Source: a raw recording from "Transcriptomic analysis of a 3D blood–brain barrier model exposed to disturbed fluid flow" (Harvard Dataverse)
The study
The authors build a bifurcating channel lined with human brain endothelial cells (hCMEC/D3), surrounded by smooth muscle cells and astrocytes in collagen-based hydrogel. They expose it to flow for 24 h and study gene expression and barrier function, including the role of lumican, a matrix proteoglycan.

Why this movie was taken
It is one of a set of permeability recordings, one per stage position, of vessels with endothelial lumican siRNA, with or without lumican added to the gel. The file name indicates knockdown; no added lumican is indicated. After the 24 h, the live vessel is perfused with 4 kDa FITC-dextran at 10 µL/min (assay inferred from channel and timing). Grey is widefield dextran fluorescence, so light from all depths is summed; cells are unlabelled. 21 frames, about 30 s apart, 0 to 602 s; the delay since dye perfusion began is unknown. Exposure 1 s, so fast movement blurs. 4.88 µm per pixel, field 3.3 mm; the paper gives a lumen radius of 472 µm. Contrast is fixed, gamma 0.8. Frames are not registered, so whole-field shifts are probably stage or device movement. Flow direction and flow region (disturbed or fully developed) are unknown. No scrambled-control movie is identified.

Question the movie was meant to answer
How does dextran fluorescence inside and outside the lumen change, if at all, over about 10 min?

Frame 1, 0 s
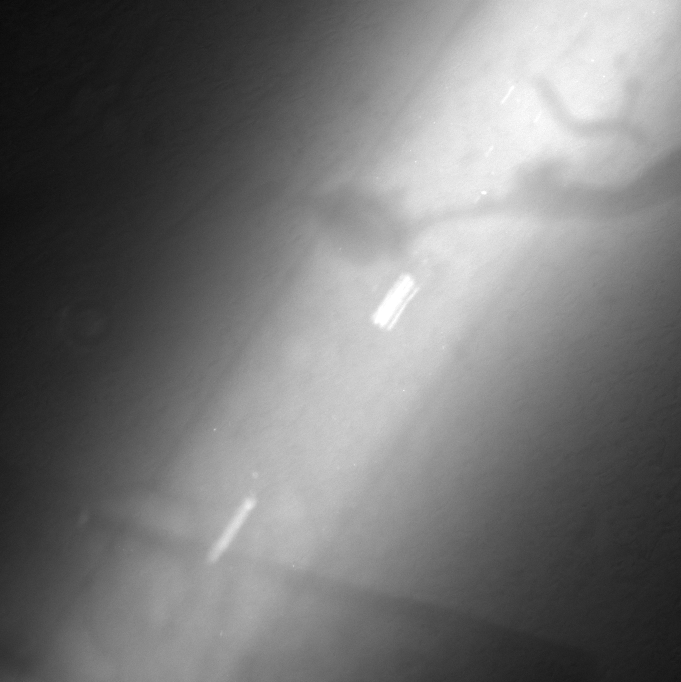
The system is an engineered brain vessel: human hCMEC/D3 endothelium lines a channel in collagen-based gel, with smooth muscle cells and astrocytes around it. In brain endothelium, tight junctions seal the clefts between cells and little is carried across in vesicles, so a small inert solute such as 4 kDa dextran should cross slowly, mainly between cells. Once across, it would spread through the gel by diffusion. Here the endothelium carries lumican siRNA, judging from the file name. Lumican is a proteoglycan that binds collagen fibrils, so its loss might alter the matrix and, through it, the junctions; the recording tests how well this wall holds tracer back.

The lumen is already filled with dextran and perfused: the bright band is roughly 0.9 mm wide, matching the stated diameter. Particles streak about 0.3 mm along its axis in the 1 s exposure, between the mean (0.24 mm/s) and peak (0.48 mm/s) speeds expected if all 10 µL/min passes through this segment.

The flanks are not dark, and signal falls off gradually, reaching farther on the flank in the close-up. Dextran may already have entered the gel there, but summed out-of-focus light or uneven illumination could look the same. A single frame cannot measure leak; the change over time can.

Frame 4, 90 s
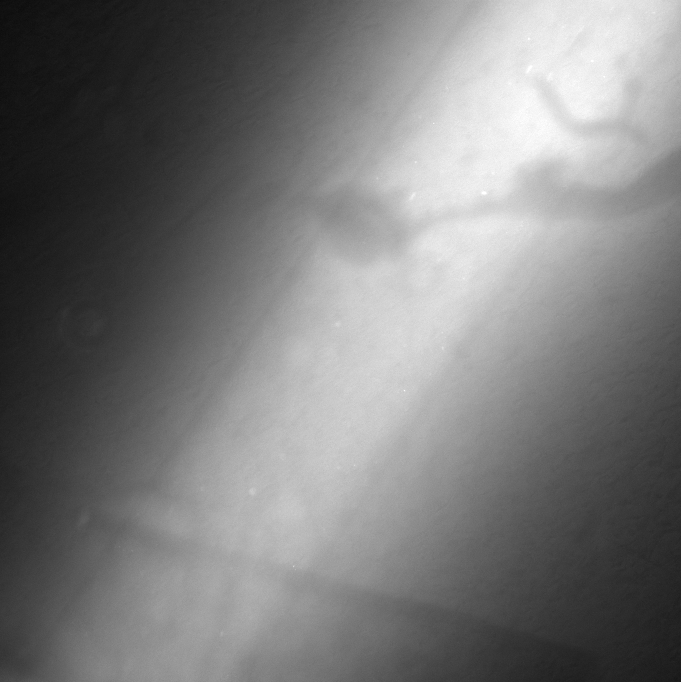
Dextran is building up in the gel beside the vessel faster than in the lumen, so the endothelium is probably already letting some tracer through. From 0 to 90 s the lumen brightens by about 2%, while the gel next to the wall gains about 5 to 7% and the dim far gel about 10%. On the brighter flank the gain is more than twice the lumen's even in absolute terms. Stray light from the lumen alone should rise only in proportion to the lumen, so it cannot explain this. The wall still keeps a strong contrast, and no local jet or plume marks a gap.

Even freely crossing 4 kDa dextran would probably diffuse only 0.1-0.2 mm in 90 s. The gain reaches much farther, so part of it probably comes from tracer that entered earlier and is still spreading, or from gel above and below focus.

Perfusion was still moving particles at 30 s, with streaks from about 0.1 to 0.3 mm, as expected if flow is fast centrally and slow near the wall. Later streaks are few and short, too sparse a sample to show that flow slowed. One particle present from 30 s stays put through 90 s, probably stuck to the vessel surface; a neighbour seen at 0 and 30 s has gone by 60 s, so not all hold.

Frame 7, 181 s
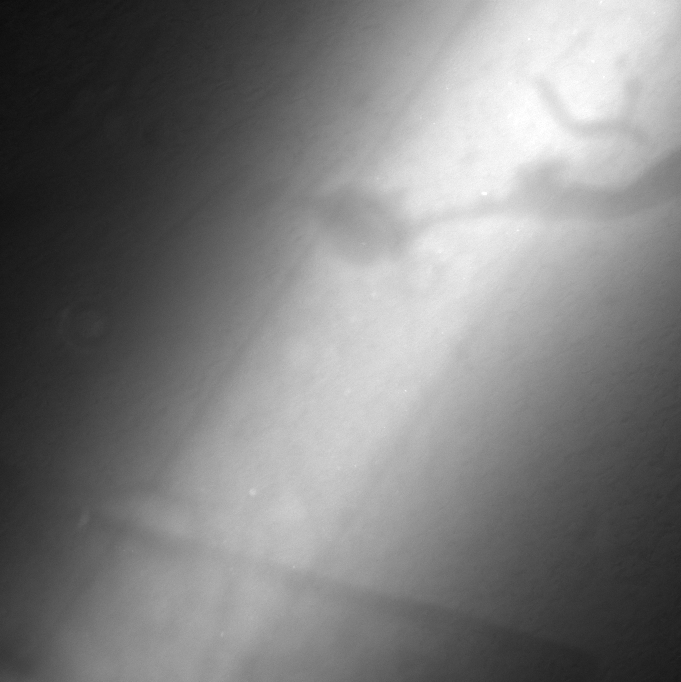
The endothelium still keeps most of the dextran in the lumen, but tracer goes on accumulating in the gel on both sides. From 90 to 181 s the lumen gains about 2%, the gel just outside either wall 5 to 6%, and the far gel about 10%, nearly the same pace as before. The absolute gain is largest beside the vessel, on the flank in the close-up, and drops across the walls into the lumen. Glare alone should track lumen brightness, so tracer crossing the wall is now the better explanation, though summed light from all depths blurs how far it has gone.

The flank gains signal broadly, with no advancing front or local plume. If dextran is crossing, it is probably seeping between many endothelial cells rather than through one large gap. Diffusion since 0 s would carry it only about 0.2 mm, so more distant signal would need earlier entry, fluid seeping through the gel, or stray light from gel out of focus. Without a control, none of this can be assigned to lumican loss.

Several particles, including the one noted earlier, hold their positions throughout, probably stuck to the vessel surface. A short streak at 120 s shows some fluid still moving.

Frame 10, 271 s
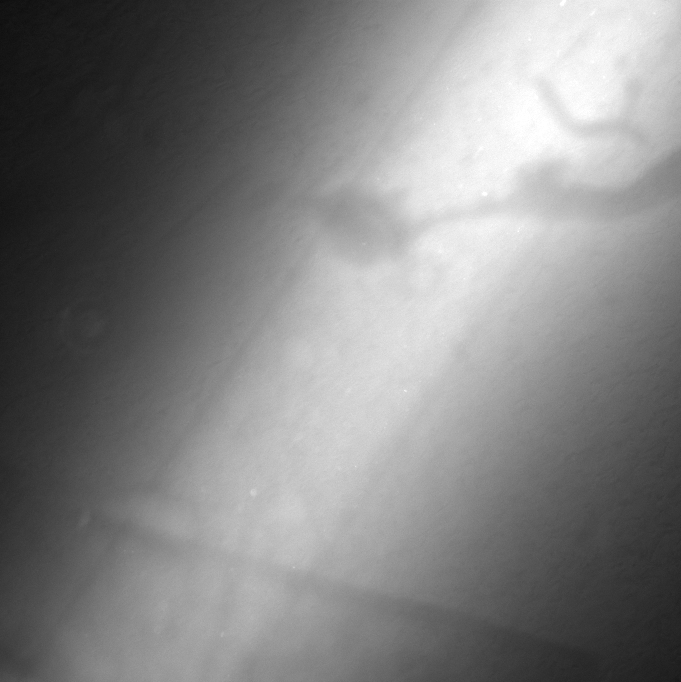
The perfused lumen keeps supplying dextran along the wall, and tracer keeps collecting outside it at an almost unchanged pace. Between 181 and 271 s the gel beside the vessel gains about 5%, while the lumen gains about 2%; on the brighter flank the absolute gain is nearly double the lumen's. The rise is again broad and without a plume, which fits seepage through many intercellular clefts. The brightest stretch of lumen nears the display limit, but the middle and dimmer stretches stay well below it and show the same small lumen gain, so hidden brightening does not account for the flank.

At 241 s a clump of bright bodies passes through the lower lumen, each drawn into a parallel streak roughly 0.2 mm long, and by 271 s it has gone. That puts it near the mean speed expected at 10 µL/min, so flow had not stopped despite the sparse streaks earlier. The clump may be shed cells or debris that took up or bound dextran, but nothing here shows where it came from. Other particles stay stuck in place.

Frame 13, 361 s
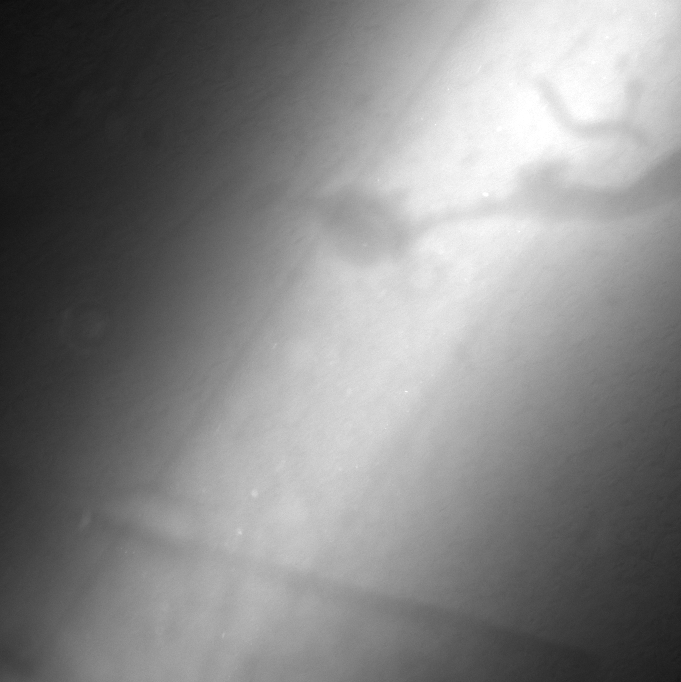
The vessel carries a second, larger shower of bright bodies at 301 s, including a dense clump, so passage of this material was not a single event. It probably consists of shed endothelial cells or debris that has bound dextran, though the perfusion line could also supply it.

Streaks of about 0.2 to 0.3 mm at 301 s fit the expected mean flow. At 331 s they are mostly shorter, about 0.1 to 0.2 mm, either because flow eased or because these bodies travel nearer the wall, where laminar flow is slow: 50 µm from it, fluid should move at about 0.1 mm/s. By 331 s a new round spot also sits in the lower lumen, and it is in the same place at 361 s when the shower has passed, so one body of the shower has probably lodged on the wall.

The endothelium shows no local breach alongside this, but dextran still builds up outside. The gel next to the vessel gains about 4% from 271 to 361 s against about 1% in the lumen, somewhat more slowly than before and without a plume. Whatever shed this material left no visible gap in this segment; the general seepage simply continues.

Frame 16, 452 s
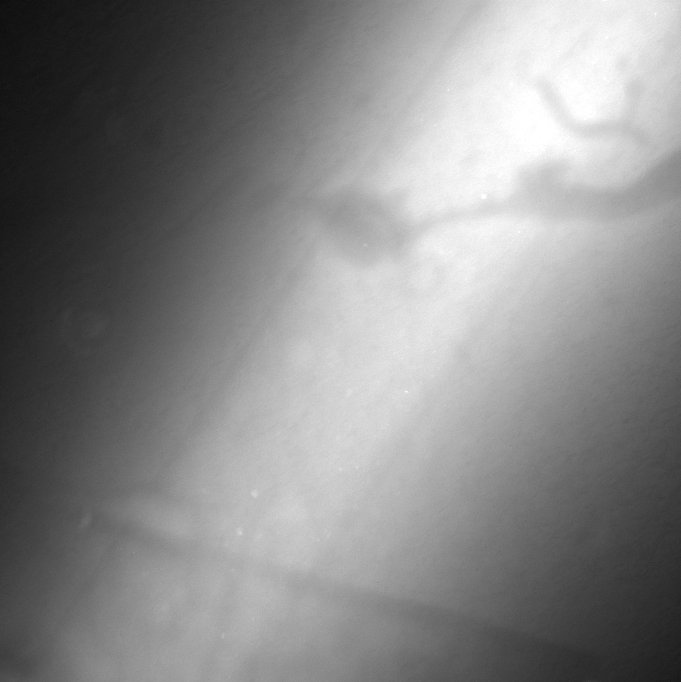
Dextran goes on collecting outside the endothelium although the lumen has almost levelled off. From 361 to 452 s the lumen gains under 1%, while the gel beside either wall gains about 3% and the dim far gel about 5%. A lumen that is nearly steady cannot supply this as stray light, so the interval supports continued leak, slower than in the first minutes. The lumen stays distinct and no plume appears, so the route is still probably many small paths.

Flow carries one bright body through the lower lumen at 391 s, with a streak of roughly 0.15 mm along the axis; by 421 s it is gone. If the full 10 µL/min passes here, laminar flow would have that speed about 80 µm from the wall. The body is probably a cell cluster or debris that has bound dextran. Fainter streaks at 421 and 452 s are shorter still, fitting near-wall transport, though a lower overall flow is also possible.

The round spot lodged in the lower lumen stays put despite this flow, which strengthens the reading that it is attached. A bright particle near the upper end, fixed in place since the start, instead changes its outline by 421 s and has moved about 15 µm along the axis by 452 s, as if its grip were loosening under shear.

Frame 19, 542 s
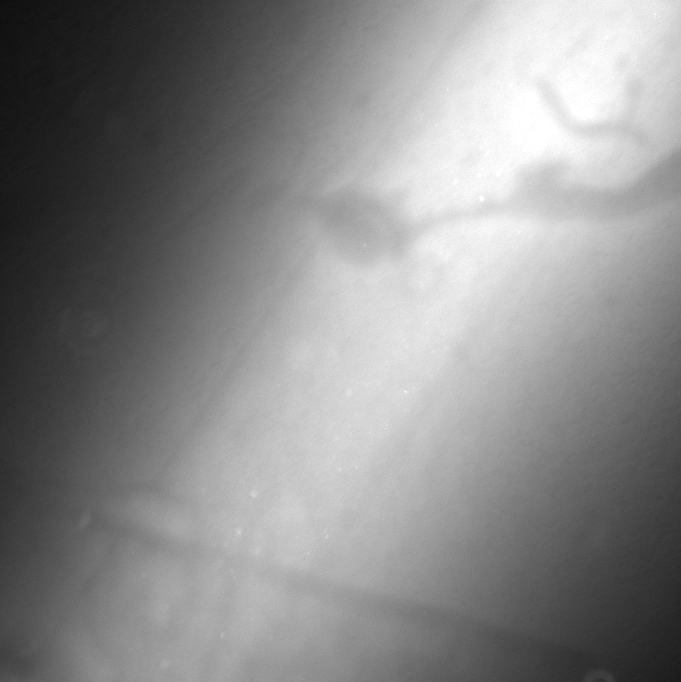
The lumen's dextran is now practically steady, yet the gel outside it still gains tracer, so the endothelium is leaking more than it first appears. From 452 to 542 s the lumen changes by less than 0.5%, while the gel beside the walls rises about 3% and the far gel about 5%, well above frame-to-frame variation. No plume appears, so a gross local breach remains unlikely.

For a vessel this wide, a permeability of 10⁻⁶ cm/s would add only about 0.4% of the lumen signal outside in 90 s. The gain seen on the two flanks together is roughly ten times that. If all of it crossed the wall here, the apparent permeability would be of order 10⁻⁵ cm/s, a rough figure because the light is uncalibrated and summed over depth. Another hCMEC/D3 chip gave 1.5 × 10⁻⁵ cm/s for 10 kDa dextran (PMC6584314), so such leakiness is plausible for this cell line.

Flow still carries small bodies past the upper wall. A faint streak at 512 s is roughly 0.06 mm long, the speed expected about 30 µm from the wall if all 10 µL/min passes here. The body lodged in the lower lumen holds on, while the loosening particle near the upper end creeps about 10 µm farther along the axis, toward the dimmer end of the segment. If shear is moving it, that is the direction of flow.

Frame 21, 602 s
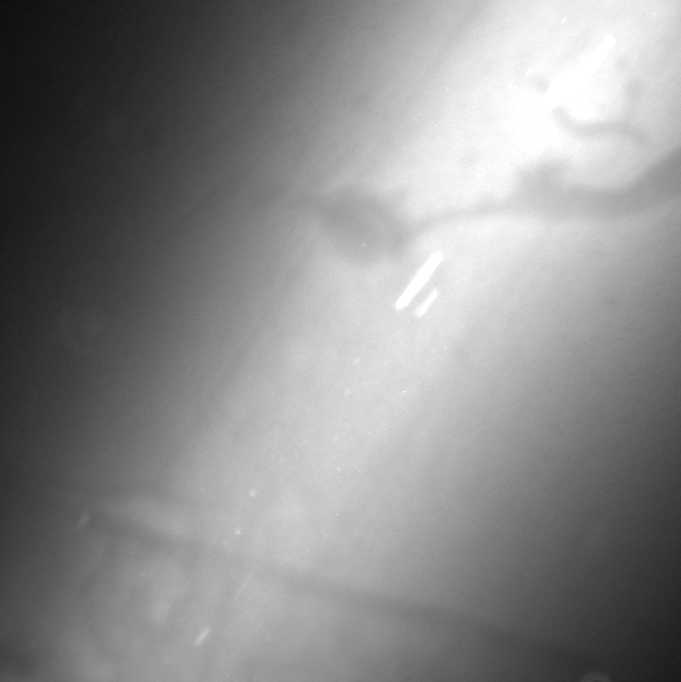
The perfused lumen carries a third shower of bright bodies, and the endothelium still holds a strong but leaking dextran contrast. At 572 s a few small bodies leave streaks of about 0.06 mm; by 602 s larger ones cross the upper lumen, one drawn out about 0.35 mm including its own size. Its speed, roughly 0.3 mm/s, lies between the expected mean and peak. A neighbour travels only about 0.1 mm in the same exposure, as expected of laminar flow if it runs nearer the wall. The short streaks earlier therefore more likely marked near-wall transport than failing flow. The bodies are probably shed cells or debris that bound dextran; their source remains unknown. The body lodged in the lower lumen stays put, but the particle that had been creeping near the upper end is gone by 572 s, so its attachment finally failed.

Dextran beside the vessel rises only 1 to 2% in this last minute, the slowest pace so far. Over ten minutes, however, the adjoining gel has gained about 30% and the far gel more than 50%, against about 8% in the lumen. The absolute gain is greatest just outside the walls and even along the segment, so tracer most likely seeps across the whole wall, with no gross breach. Without a scrambled control, this says nothing about lumican loss.

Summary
Human brain endothelial cells line this engineered vessel and separate perfused 4 kDa dextran from the surrounding gel. Tight junctions narrow the clefts between such cells, but hCMEC/D3 layers are only moderately tight, probably because they make little claudin-5 (PMC7449095). Lumican knockdown might weaken this barrier further through the matrix, but the movie cannot test that without a scrambled control.

At 0 s the lumen was already filled and flowing. Over ten minutes the lumen brightened by about 8% and then nearly levelled off, while the gel beside both walls gained about 30% and the far gel more than 50%. The gain was fastest in the first 270 s and slowed afterward. The lumen stayed distinct, and no jet or plume revealed a large breach.

Flow carried bright bodies past at 0-30 s, 241 s, 301-331 s, 391 s and 572-602 s, probably shed cells or debris. Speeds of about 0.3 mm/s at 602 s, between the expected mean and peak, show that flow persisted. One body lodged in the lower lumen by 331 s and stayed; another, fixed from the start, began to creep along the axis by 421 s and was gone by 572 s.

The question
Fluorescence rises slightly inside the lumen and clearly outside it: compare 0, 181 and 602 s. The gel just outside the walls gains more signal than the lumen even in absolute terms, about three times more on the brighter flank, and the gain steps up at the two walls. Stray light from a lumen that brightened by only 8% cannot produce that, and the middle of the lumen is not near saturation. Dextran is therefore accumulating in the gel. Because the rise is even along the segment, broad seepage between many endothelial cells is the likeliest route, though tracer that entered before recording, or elsewhere, may contribute. If it all crossed this wall, the apparent permeability would be of order 10⁻⁵ cm/s, a rough and uncalibrated figure. Other recordings of the set, including two with lumican in the gel (one inferred from its file name), also show gel brightening proportionally more than lumen, so this rise alone is no sign of a knockdown effect.

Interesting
1. Bright bodies arrive in bursts. They could be endothelial cells or fragments shedding intermittently, with dextran bound or taken up. Passage at several times is certain, but each frame samples only 1 s in 30, so the true rhythm is unknown, and a cellular origin is a guess. Collecting the outflow, staining for CD31, nuclei and viability, and running a cell-free channel would test it.

2. Small bodies remain on the vessel for minutes: one from 30 s and another from 331 s, both still there at 602 s despite flow. A third held still for over six minutes, crept about 25 µm, then vanished. They may adhere to endothelium or to exposed matrix where cells were lost. Retention and the one release are fairly certain, the adhesion site unknown. Confocal imaging with junction and collagen labels, followed by stepped increases in shear, would distinguish these.

3. Dextran signal reaches farther into one flank than the other. This could reflect patchy barrier function or unequal gel porosity. But the asymmetry is already present at 0 s and the two flanks gain similar fractions, about 33% and 30%, so uneven illumination or depth may be the simpler cause. A pre-dye background, flat-field correction, confocal sections and repeat imaging after rotating the device would test it.

